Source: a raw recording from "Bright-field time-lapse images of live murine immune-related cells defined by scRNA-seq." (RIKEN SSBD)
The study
The depositors filmed single live mouse cells, then isolated each with an automated cell picker and profiled it by single-cell RNA sequencing, which gave its type. One set covers three cell lines (T cell, leukemia, hematopoietic progenitor); another covers primary blood CD4+ T, CD8+ T and B cells.

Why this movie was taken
It is one of many recordings pairing a cell's bright-field images with its sequencing-defined type. This cell was assigned to the leukemia line; the three lines were apparently imaged as a mixture (inferred from the file name). Single panel, greyscale transmitted light, one focal plane, Nikon Ti2-E, 20x objective. There is no fluorescent marker: brightness is optical contrast and depends on focus. 30 frames, 1 min apart, 0 to 29 min. The field is a 32 x 32 µm crop, enlarged 4x to 0.08 µm per pixel, with fixed contrast and no frames dropped or averaged. The crop appears re-centred on the cell, so travel across the dish cannot be read and neighbours or debris may shift. Any other cell in view is of unknown type. No treatment or control is recorded; medium, temperature and substrate are unknown.

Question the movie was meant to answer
No specific question is stated; what do this cell's shape, outline and internal texture look like over 29 min, and do they change?

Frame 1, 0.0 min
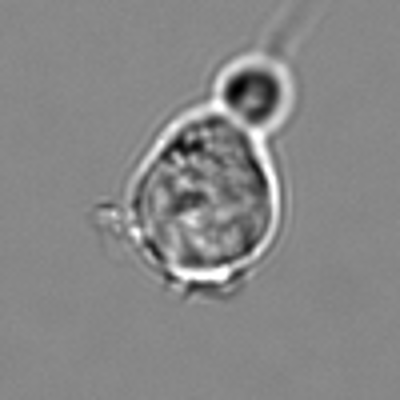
The subject is a single live mouse leukemia cell, its type assigned afterwards by sequencing. In such white blood cells, a thin actin cortex under the plasma membrane sets the outline: actin polymerisation pushes out ruffles and lamellae, myosin II contraction rounds the body or squeezes the rear, and weak cortex attachment lets blebs swell. A large nucleus usually fills much of the cell, with organelles packed around it. Nothing is labelled, so contrast comes from refractive index and focus, and the recording tests only whether shape and texture change over half an hour without a recorded stimulus.

The cell now looks intact and polarised. Its body is pear-shaped, about 12 by 13–14 µm, with a continuous, sharp boundary and richly textured contents. Coarse granules, probably vesicles or mitochondria, cluster toward the narrow end; no nuclear border can be drawn with confidence. Thin, irregular protrusions at the broad end and on one flank resemble ruffles, so that end may be the front and the narrow end the rear, though a still frame cannot show direction.

A smooth sphere about 5 µm across abuts the narrow end, with a faint strand beyond it. It could be a large bleb, an apoptotic body or an attached particle; whether it changes with the cell should help decide.

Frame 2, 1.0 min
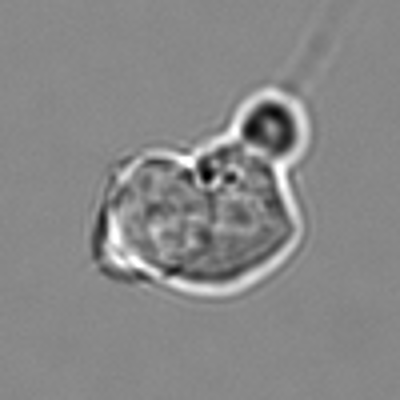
The cell has redirected its protrusive activity within a minute: its body now spreads sideways to about 16 by 11 µm, and the ruffles that edged the broad end have given way to a folded margin on one flank, leaving the old broad end smooth. Local actin assembly probably drives the new lobe while myosin-rich cortex holds the membrane in at the notch between lobe and sphere-bearing end, though rolling of the cell could add to the change. The notch is one-sided, so it gives little support for division.

The coarse granules now sit compactly beside the notch, still on the side near the sphere, as expected if organelles stay behind the advancing lobe. A faint line running inward from them could be a membrane fold or a groove in the nucleus.

The sphere keeps its size and contact, and the strand persists, through this large remodelling. That weakens the case for a short-lived bleb, but an attached cell fragment or particle remains possible.

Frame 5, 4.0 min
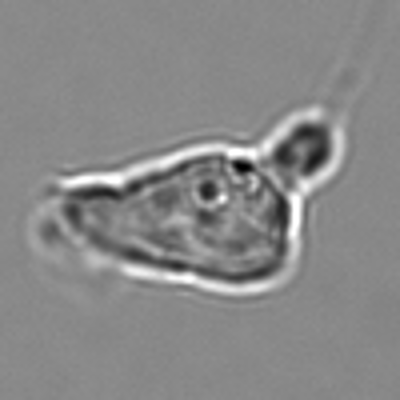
The cell is choosing a leading edge by trial: the notch is gone by 2 min as the body rounds up, a broad ruffled sheet fans out opposite the sphere at 3 min, and by 4 min that sheet survives only at one end. The body is now a wedge about 18 µm long, tipped by a thin, blurred veil. Actin assembly probably drives each sheet, and competition between sites plus cortical contraction would leave one front. The loss of the notch within a minute further argues against division.

The coarse granules stay mostly at the sphere's base, but one round, sharply rimmed body, probably a vacuole or lipid droplet, now stands apart, deeper in the cell.

The sphere has become oval and shows a grey neck to the body. This deformation makes an inert bead less likely and suggests a uropod-like rear knob, with the strand as a trailing membrane tether, although an attached soft fragment could also stretch.

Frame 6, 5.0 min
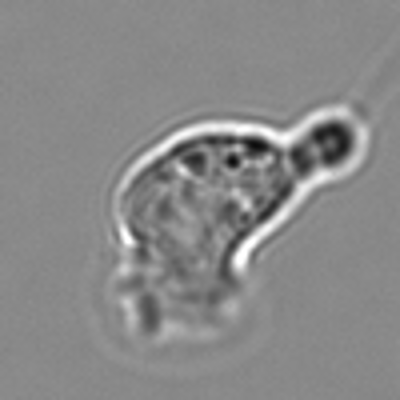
The cell has begun to crawl. Measured against the stationary background, which reveals the motion that re-centring hides, body and knob have both moved about 10 µm in the last minute, along the wedge and directly away from the knob. The body now fills the ground where the wedge's tip lay, so cytoplasm has caught up with that front. A broad, blurred sheet about 10 µm wide already fans out from the adjacent side, turning the heading. Branched actin assembly probably drives the sheet, whose faint edge suggests it is thin or lifted out of focus, while the rear lets go and is pulled in, probably by myosin contraction.

The knob stayed nearly still while the cell tried out its fronts and now follows the body, as a rear should. It has lengthened toward the body, and both share one smoothly tapering outline, with the strand trailing from its tip. This strengthens the uropod reading, although a dragged fragment would also follow, and a pale band across the neck leaves continuity of the cytoplasm unproven. The granules and the dark, round body stay in the half nearest the knob, while the half toward the sheet is finer in texture, consistent with organelles held behind the front.

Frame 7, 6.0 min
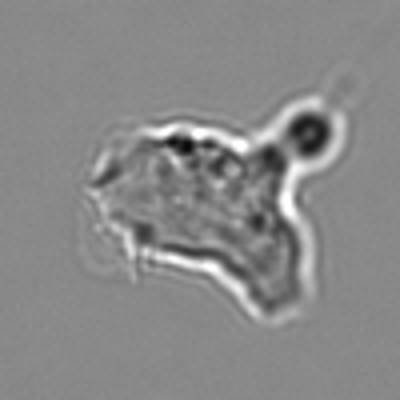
The cell keeps crawling, its body and knob both moving 5 to 6 µm in the last minute, but its front has split. The body has advanced over the inner part of the broad sheet while the sheet's outer edge has withdrawn, and two protrusions now diverge: a ragged, spiky edge at the end farthest from the knob and a blunt, smooth lobe on the flank nearer it. The front seen at 5 min did not last, but the rear did. Actin assembly has probably shifted along the cortex, with contraction holding in the concave margin between the two. The fine spikes could be filopodia, ruffle folds or retraction fibres. The lobe's smooth rim suggests a thicker pseudopod rather than a thin veil.

The knob has rounded up again, and a grey neck separates it from dark material now at the body's corner. The strand points back to about where the knob sat a minute ago, as expected of a fibre drawn out behind it. Reversible stretching fits a soft uropod or a tethered fragment, so continuity remains open. Dark granules now lie along one margin well forward of the knob, with another near the lobe's base, so the organelles are less confined to the rear than before.

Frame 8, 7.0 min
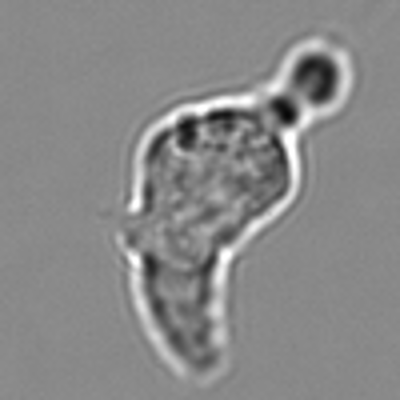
The cell has settled its competition between protrusions in favour of one: the ragged, spiky end has shrunk to a small nub on the flank, while a smooth, tapering lobe about 10 µm long and 6 µm wide now projects roughly opposite the knob. The lobe leaves the body near the formerly concave margin, and the ground held by the flank lobe is empty, so either the flank lobe has swung about 7 µm round as the body turned or a new protrusion has replaced it. Its thick, well-defined rim suggests a pseudopod filled with cytoplasm, driven by actin assembly and perhaps by pressure from the contracting body, rather than a thin sheet.

The main body has rounded to about 12 µm and narrows at the lobe's base, where a faint arc could be the leading border of the nucleus or of the granular cytoplasm. The dark granules remain along the margin near the knob. The front has lengthened while the knob has shifted about 3 µm the other way, so the cell is stretching rather than travelling this minute. The dark material at the body's corner has become a compact body within the neck, under an outline shared with the knob. This favours a uropod with cytoplasmic continuity, although a tethered fragment remains possible.

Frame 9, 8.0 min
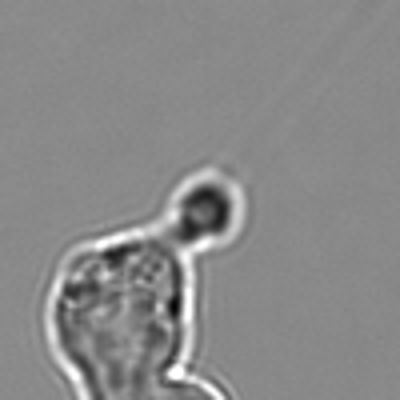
The cell is crawling toward its lobe with the knob in tow. Against the stationary background the knob has advanced about 8 µm in a minute, along the lobe's direction, reversing its backward shift of a minute ago; the body's own step cannot be measured because its front has left the view. This is a fast step, though below the 13 to 17 µm/min averaged by T cells crawling on ICAM-1 [PMC2994845]. The strand now runs straight back from the knob's tip, through where the knob sat a minute ago, as expected of a membrane tether or retraction fibre drawn out behind a moving rear.

The body has narrowed to about 11 µm and tapers forward, probably through cortical contraction. Beyond a sharp notch on one flank, the cell flares out again, so its front has probably widened or branched, but most of it lies outside the view. The granules remain mainly in the half nearest the knob.

The compact body in the neck now merges with the knob's dark contents, giving them a comma shape. This fits material passing within a uropod, though overlap of separate structures is possible.

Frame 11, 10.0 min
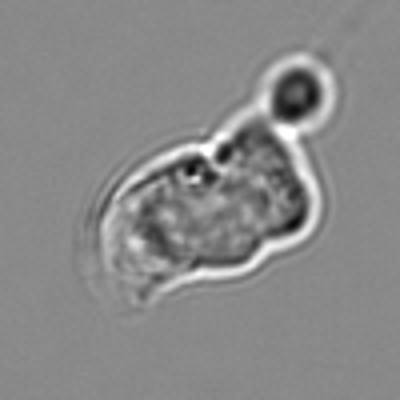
The cell is again building thin protrusions in two places, then drawing itself out along one axis. At 9 min, a ragged sheet about 9 µm wide extended roughly opposite the knob, while a clear, smooth dome about 7 by 2.5 µm rose beside the knob, outside a still-visible scalloped body edge. The dome looks like a bleb, with pressure lifting membrane off the cortex, though a thin actin veil is possible. By 10 min it is gone and granular cytoplasm fills a shoulder there, so it has either been retracted or filled.

The body is now about 18 µm long, tapering to the knob, and its layered thin veil lies at the far end, probably the current front. Dark granules flank a one-sided notch, probably a local contraction.

The cell has gone on crawling away from the knob's side: by 9 min body and sheet covered the ground the long lobe reached at 7 min, and over the two minutes body and knob moved a further 5 to 6 µm. The lobe was thus a productive front that the rest of the cell moved into. The knob's contents are round again, so the comma gives little support for material passing through the neck.

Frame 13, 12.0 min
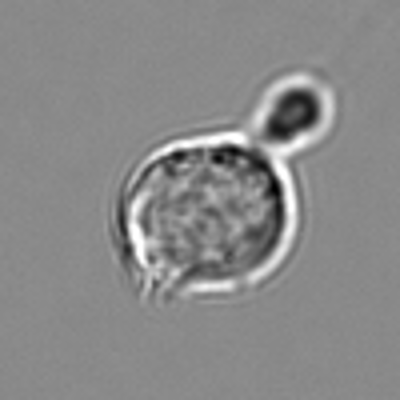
The cell has stretched out, then collapsed its front and rounded up. At 11 min it was drawn out to about 22 µm, its ragged, thin front opposite the knob; by 12 min the body is nearly round, about 13 by 14 µm. Weakened adhesion at the front with myosin-driven cortical contraction would explain so fast a recoil. A few short spikes and a narrow, dark-edged veil remain where the front was, probably folded or retracting membrane, so protrusion is suppressed rather than abolished. The similar rounding at 2 min reversed, which makes a pause in crawling likelier than entry into mitosis.

The one-sided notch is gone by 11 min, as expected of a transient contraction. A granule-poor stalk then joined the body to the knob; by 12 min it has shortened, and the knob is pear-shaped, its dark contents pointing toward the body. The knob thus deforms with the body's pull, but a pale gap still leaves shared cytoplasm unproven. Dark granules line the cortex on the knob side, so the interior keeps its polarity despite the rounding.

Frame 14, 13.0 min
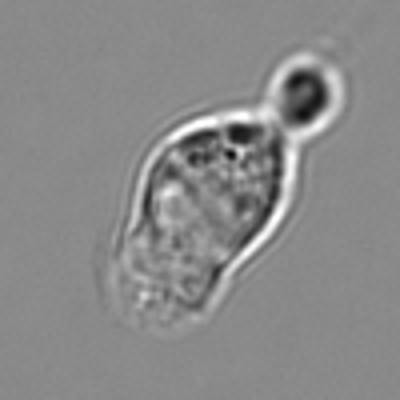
The cell has resumed polarised protrusion: within a minute of rounding up, it has stretched to about 20 by 11 µm and pushed out a broad front, about 9 µm wide, from the side that kept the residual spikes and veil. This supports the reading of 12 min as a pause rather than entry into mitosis. It also suggests that the site stayed primed for actin assembly, since the front regrew in nearly the same direction, opposite the knob. Fine granular material fills the lobe almost to its blurred edge, so cytoplasm has probably flowed in behind a thin leading margin, helped by contraction of the smooth-sided rear. The flanks bend inward at the lobe's base, probably where the stiffer cortex gives way to the protruding region.

The coarse, dark granules stay near the knob, though some now lie deeper than the cortex. The knob's contents have rounded up again behind a pale band, so its pear shape was a reversible deformation and cytoplasmic continuity remains unproven.

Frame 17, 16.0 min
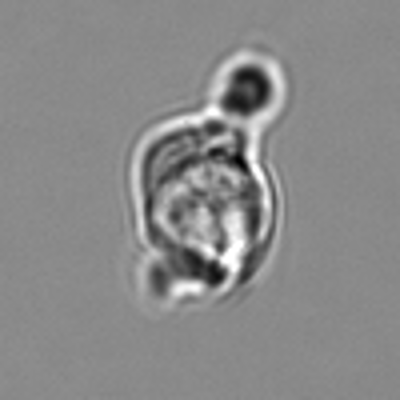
The cell kept its front for two minutes and then contracted, shortening to about 15 by 12 µm and abandoning its old axis. At 14 min the front was ragged and the margin beside the knob dipped inward. By 15 min the front was about 11 µm wide, and a nearly transparent veil fanned 5 µm beyond one corner, probably a thin actin sheet. By 16 min that sheet is gone, and the body has swung about 8 µm sideways off its ground while the knob moved only about 4 µm. The remnant is a compact, high-contrast fold, as expected if lost adhesion and myosin contraction heap membrane and cytoplasm into a thicker mass.

Inside, a rounded domain about 9 µm across now has a clear border. It could be the nucleus, exposed as the cell thickens, or an overlying fold of cell body; its sudden appearance leaves both open. Dark granules and layered streaks are packed between it and the knob, so rear polarity persists. A thin clear rim along the flank toward which the body swung may be a shallow bleb or veil, and possibly the start of a new heading.

The knob's contents point toward the body again, repeating the reversible deformation at 12 min. Recovery would indicate another pause; continued shrinkage or blebbing would suggest injury.

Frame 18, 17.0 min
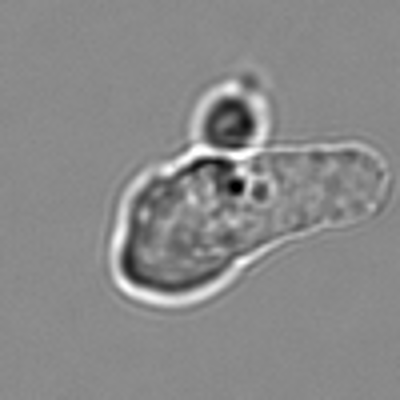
The cell has recovered from its contraction by throwing out a new front, so 16 min was another pause and injury looks less likely. Within a minute a smooth lobe about 11 µm long and 6 µm wide has grown from the flank that carried the clear rim, taking the cell to about 23 µm. The heaped-up old front has given way to a smooth, rounded, thick-edged end. Fine granules fill the lobe to its tip, so cytoplasm has flowed in. Its low contrast and fine rim suggest it is flatter than the body, probably spread by actin assembly with pressure from the contracting body behind. The clear rim may have been its precursor.

The rounded internal domain no longer has a border, which weakens its reading as the nucleus. Two round, dark bodies, probably vacuoles or droplets, sit at the lobe's base.

The knob, round again, has been drawn about 6 µm after the body and sits against the cell's side, beside that base, with a pale band between. A settled uropod would lie opposite the front, but this front arose across the old axis within a minute. A rear that has yet to realign therefore explains the position as well as an attached fragment does.

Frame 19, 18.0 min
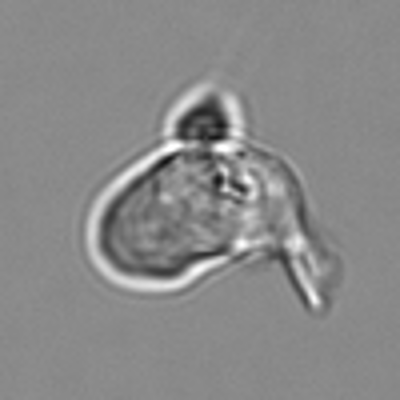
The cell has collapsed its smooth lobe within a minute, repeating its cycle of extension and recoil. Only a rounded shoulder about 5 µm deep remains, and a thin, high-contrast blade about 6 µm long, edged by a faint veil, now projects from it at a steep angle to the old lobe. Lost adhesion and cortical contraction probably drew the cytoplasm back, leaving a thin actin sheet folded or seen edge-on; a new protrusion is also possible. The opposite end stays smooth and rounded, consistent with a contractile cortex.

The two dark bodies at the lobe's base now appear as a spot and an elongated rod, probably crowded or reoriented by the retraction, though focus could alter their form.

The knob has become a cone, its broad base on the cell and its tip aligned with a faint strand. Its dark contents now point outward rather than toward the body, suggesting that the strand is a tether under tension. A narrow grey bridge crosses the pale band, and the knob lies more nearly opposite the protrusion, partly restoring the uropod reading without excluding a soft fragment.

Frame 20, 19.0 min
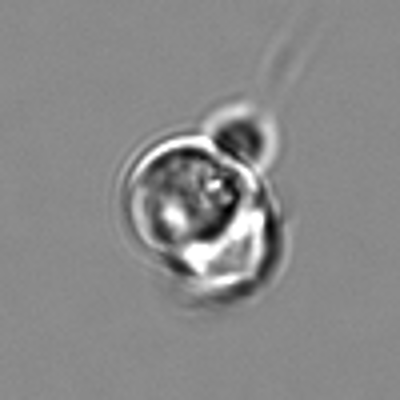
The cell has completed its recoil and rounded up. Its shoulder and blade have gone, leaving a compact body about 12 by 14 µm, consistent with lost adhesion and strong cortical contraction. A pale, faceted compartment about 5 µm across now caps the side where the protrusions were, held under a dark-edged outer rim. It may be a cup of folded lamella or a broad bleb. Thickening or lifting of the cell probably exaggerates its contrast.

A sharply bordered, dense domain about 9 µm across has reappeared with rounding, as at 16 min. Because it contains granules and intense spots, it is more likely the contracted granular cell body than the nucleus alone.

The knob has relaxed from a cone to a sphere flattened against the body, and the grey bridge is no longer visible, so cytoplasmic continuity is again unproven. The strand persists as two faint parallel lines, probably one tether out of focus. Earlier recoveries favour another pause, but renewed protrusion is needed to exclude injury.

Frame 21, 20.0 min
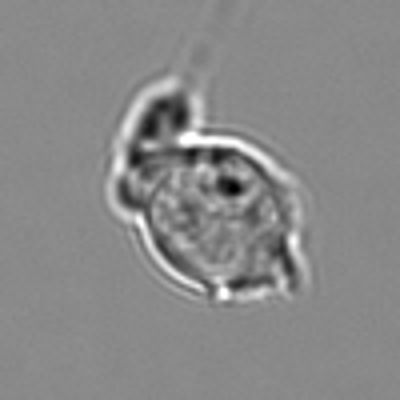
The cell has come out of its contraction and is on the move again, which supports 19 min as another pause and weakens the case for injury. The body has relaxed into a broad wedge about 13 µm across and has advanced about 8 µm, along the direction of the lobe it lost, while the knob shifted less than 2 µm. A short, ragged margin with two small points has formed opposite the knob, probably a new ruffle or the unfolding old front. The pale compartment and dense domain vanished together, so both probably reflected temporary folding and thickening. The interior is now finely granular, with one dark body about 2 µm across, probably a vacuole or droplet, on the knob side.

The body has thus moved on and left the knob behind, which is why the knob now lies at the trailing corner and is drawn out, with the strand still at its tip. A rear that stays stuck while the front advances would look like this. Its outline runs smoothly into a small flank bulge, and grey material interrupts the pale band. This is the strongest support yet for a uropod sharing cytoplasm with the cell, although overlap remains possible. A thin arc separates the bulge from the granular body, perhaps the nuclear border or a membrane fold.

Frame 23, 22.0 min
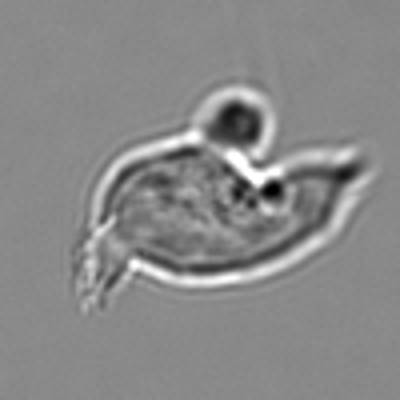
The cell became bipolar, then moved toward one of its ends. At 21 min it threw out a broad, nearly flat sheet, about 8 µm at its ragged edge, and, from the opposite side, a pointed, streaked process about 7 µm long, reaching about 22 µm overall. Competing actin sites probably built both. By 22 min the process has filled into a thick, smooth taper reaching about 4 µm further, and the body has advanced about 5 µm behind it, so the taper is the front. The sheet has crumpled into a narrow, spiky fringe that still sits on the ground it had covered, as expected of folded lamella and retraction fibres left attached behind a moving cell. Its renewed protrusion further weakens the case for injury.

The largest dark body and smaller granules cluster at the taper's base, beside a sharp notch, so here the organelles have been carried forward rather than held at the rear.

The knob, left behind at 20 min, has jumped about 11 µm in the direction of travel and sits, round again, on the flank between the two ends, behind a pale band. Sudden release of a stuck rear would explain the jump. Its flank position keeps a tethered fragment possible.

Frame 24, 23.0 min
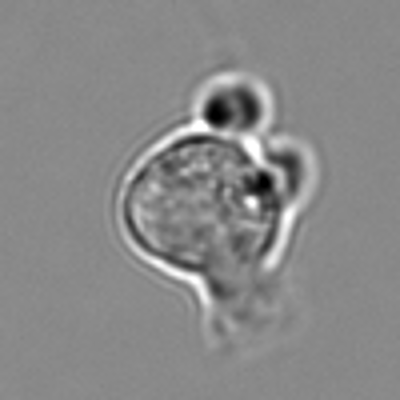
The cell has moved into its leading taper and is now turning. Within a minute the body has advanced about 7 µm onto the ground of the taper, leaving a rounded body about 13 by 11 µm, and the trailing fringe has been pulled in. The taper did not simply withdraw; the cell caught up with it. A blurred, ragged sheet about 6 µm long now spreads from the side opposite the knob. It is a new front rather than the old fringe, which lay more than 15 µm away. Actin assembly probably drives it while cortical contraction rounds the rest.

The taper's tip probably survives as a granule-free bulge about 6 by 3 µm beside the knob, since it stands where the tip was, with the largest dark body still at its base. A pale line separates the bulge from the granular cytoplasm, as in a bleb lifted off the cortex by contraction, though folded membrane from the taper is also possible.

The knob has kept pace, moving about 6 µm, and again lies behind the new front, but its contents now appear as a dark spot and a crescent. They may have rearranged or rotated; the pale band still leaves cytoplasmic continuity unproven.

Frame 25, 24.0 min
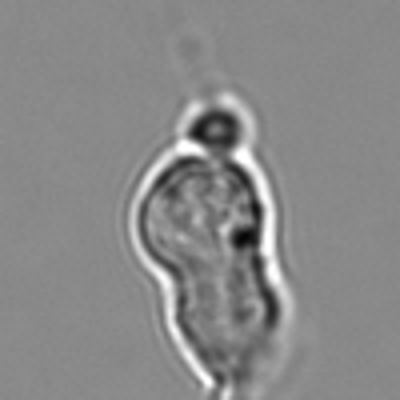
The cell has committed to the front it was building a minute ago and is crawling along it: it has stretched along the axis through the knob, and body and knob have moved roughly 10 and 7 µm in that direction. Its body is now at least 19 µm long, and the ragged sheet has become a thick, finely granular lobe about 8 µm wide, tapering to a tip at the edge of the view. Cytoplasm has probably flowed in behind the actin-rich margin, pushed by contraction of the rear, which has narrowed from about 13 to 9–10 µm. A waist separates the two; lengthwise streaks through it could be flowing cytoplasm or membrane folds.

The flank bulge has gone, leaving a smooth cortex, as expected if a bleb was retracted. The largest dark body stays in the rear half, just behind the waist.

The knob trails directly behind the front, flattened against the body. A grey neck crosses the pale band, renewing support for a uropod with shared cytoplasm, though earlier bridges disappeared. A faint, blurred spot lies beyond the knob, on the line of the strand, perhaps a tether swelling or debris.

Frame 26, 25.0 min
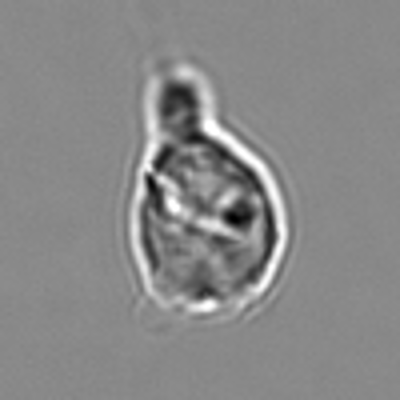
The cell has pulled its rear in behind the front it extended a minute ago. It has shortened from at least 19 µm to about 14 µm while staying about 12 µm wide, but the shortening is at the back: the knob and the rear margin have advanced about 8 µm, and the body now fills the ground the lobe had reached. Release of the rear and myosin-driven contraction probably moved the cytoplasm forward, completing a crawling step rather than undoing it. Only a blunt, uneven margin with a faint veil remains opposite the knob; part of the lobe lay outside the view at 24 min, so some retraction of its tip is possible.

A sharp oblique line about 9 µm long now crosses the cell from a small flank notch, beginning about where the waist lay. The largest dark body still lies just on its knob side, so the line is probably the waist collapsed into a membrane fold between coarse rear and finer front cytoplasm. Its sudden, one-sided appearance argues against a division furrow.

The knob has been drawn into a column about 5–6 µm long. Its ring-like contents are now mottled grey and reach the body without a pale band, the clearest support yet for a uropod with shared cytoplasm, though overlap or a focus change could mimic this.

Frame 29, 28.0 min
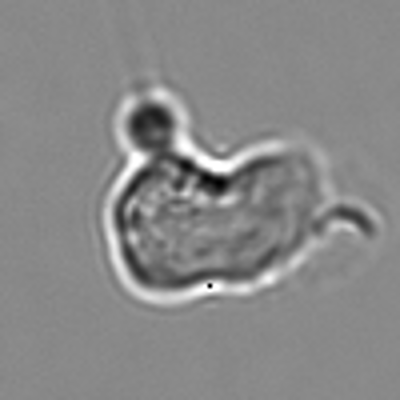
The cell has crawled about 14 µm in three minutes while rebuilding its front three times, so its leading edge is unstable but its travel is not. By 26 min it had pushed out a smooth, cytoplasm-filled finger about 8 µm long and moved that way. By 27 min the finger was gone, body and knob had moved a further 8 to 10 µm on a heading turned away from it, and a nearly transparent sheet fanned about 16 µm across opposite the knob, ridged by ruffles, probably branched actin spreading over the substrate. By 28 min the cell has almost stopped. A thick, finely granular lobe has filled one side of the sheet's ground and the rest has withdrawn, leaving a curved blade about 5 µm long and a faint veil, probably remnants of the sheet folded on edge.

The body is now kidney-shaped, about 17 by 11 µm. The largest dark body and coarse granules crowd the concave flank between knob and lobe, so organelles still trail the front. The oblique line had vanished by 26 min, confirming a transient fold.

The knob trailed both long steps. It had rounded up again behind a pale band by 27 min; only a narrow grey neck shows now. The column at 25 min was therefore reversible stretching, and shared cytoplasm remains unproven.

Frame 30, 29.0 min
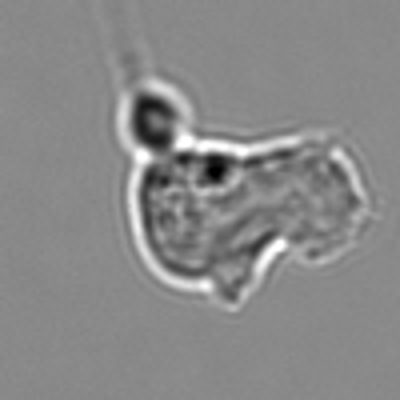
The cell ends the recording still remodelling but nearly in place, elongated to about 19 µm with a broad, finely granular front. The curved blade has gone, and the lobe now carries a ragged margin about 8–10 µm wide, probably where actin assembly has resumed. The formerly concave flank has nearly straightened, while the opposite flank has bent into a deep notch beside a pointed spur about 3 µm long. The spur's tip lies close to where that flank's margin was a minute ago, so it is probably membrane left attached as the flank drew in, rather than a new protrusion. Oblique streaks through the waist suggest folds or cytoplasm drawn toward the lobe. The largest dark body and coarse granules remain on the knob side.

The knob has become a teardrop pointing along its clearer strand, as expected under tension. A grey neck persists. Shared cytoplasm is still unproven, but the knob's habit of trailing the moving body favours a uropod.

Across 29 min, this cell repeatedly extended, recoiled and crawled without visible division or lasting collapse. Measured against the background, body and knob each ended about 55 µm from where they began, after a bout of travel on one heading, a stall and a turn, and a second bout on another.

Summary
This leukemia cell crawls by repeatedly extending a front, moving its body into it and releasing its rear. Local actin assembly probably pushes out the fronts, while myosin contraction and lost adhesion pull fronts or rear in; none of these molecules was imaged. The cell began pear-shaped (0 min) and tried competing fronts with its knob nearly still until 3 min, then moved about 30 µm from 4 to 11 min, into sheets and a cytoplasm-filled lobe (7 min). It recoiled and rounded up at 12 min, regrew a front in place at 13 min, swung sideways at 16 min, and extended and lost another lobe by 19 min. From 19 min it travelled again: it was briefly bipolar at 21 min, followed its tapered end to 23 min, then turned and moved about 30 µm by 27 min. The shortening at 25 min was the rear catching up. It ended elongated and nearly in place at 29 min, about 55 µm from its start. Ragged sheets, smooth lobes and possible blebs suggest both actin-driven and pressure-driven protrusion. Coarse granules mostly stayed near a persistent, deformable knob about 5 µm across that usually trailed. The cell did not divide or visibly die.

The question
The movie clearly answers the descriptive question for this cell: shape, outline and texture all change, often within a minute. The outline passes from pear-shaped with small ruffles (0 min) to a body with a long lobe (7 min), a compact, folded form (16 min), an elongated form with a spiky fringe and a smooth taper (22 min), and a notched form with a ragged front (29 min). Texture ranges from finely granular in extended lobes to layered and high-contrast when the cell contracts, partly because thickness and focus change. Many of these shapes are phases of crawling, which becomes clear once the re-centring is undone using the stationary background, assuming the stage returned to the same place each minute. A rounded leukemia cell treated the same way hardly moved. No label identifies the structures or forces, and one cell cannot show which features typify leukemia cells; of three others examined, one stayed round and two crawled with a similar rear knob.

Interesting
1. The knob is probably a uropod. In 10 of 14 one-minute steps of 4 µm or more it lay behind the moving body; it stayed put while the body advanced at 20 min and jumped about 11 µm at 22 min, like a rear letting go. In two other leukemia cells a similar knob is plainly continuous with the body. In T cells, uropods project upward from the rear and thin rear extensions appear when adhesions fail to release [PMC2994845], which would suit the blurred strand. Here a pale band often separates knob from body, so an attached fragment is not excluded; it could also add RNA to the sequencing profile. Photobleaching a cytoplasmic reporter would test continuity; annexin V and ERM staining would help identify the knob.

2. Shortening has two meanings. At 12 and 18–19 min the front recoiled toward the rear; at 25 min the rear advanced to the front. I am confident of this distinction, but not of the cause or of any rhythm. Imaging actin and myosin reporters every few seconds, on substrates of different adhesiveness and with Arp2/3 or myosin II inhibitors, would separate weak adhesion from contractile cycling.

3. The granules' rear position has a parallel in dendritic cells, where lysosomes gather at the uropod and promote myosin II contraction [PMC8184920]. Whether these granules are lysosomes is a guess; an acidic-organelle dye would test it. New fronts often form opposite the knob, although the 17-minute lobe and 22-minute taper do not, so any rear cue biases rather than fixes polarity. Tracking centrosome and rear markers, or cutting the knob off by laser, would test this.

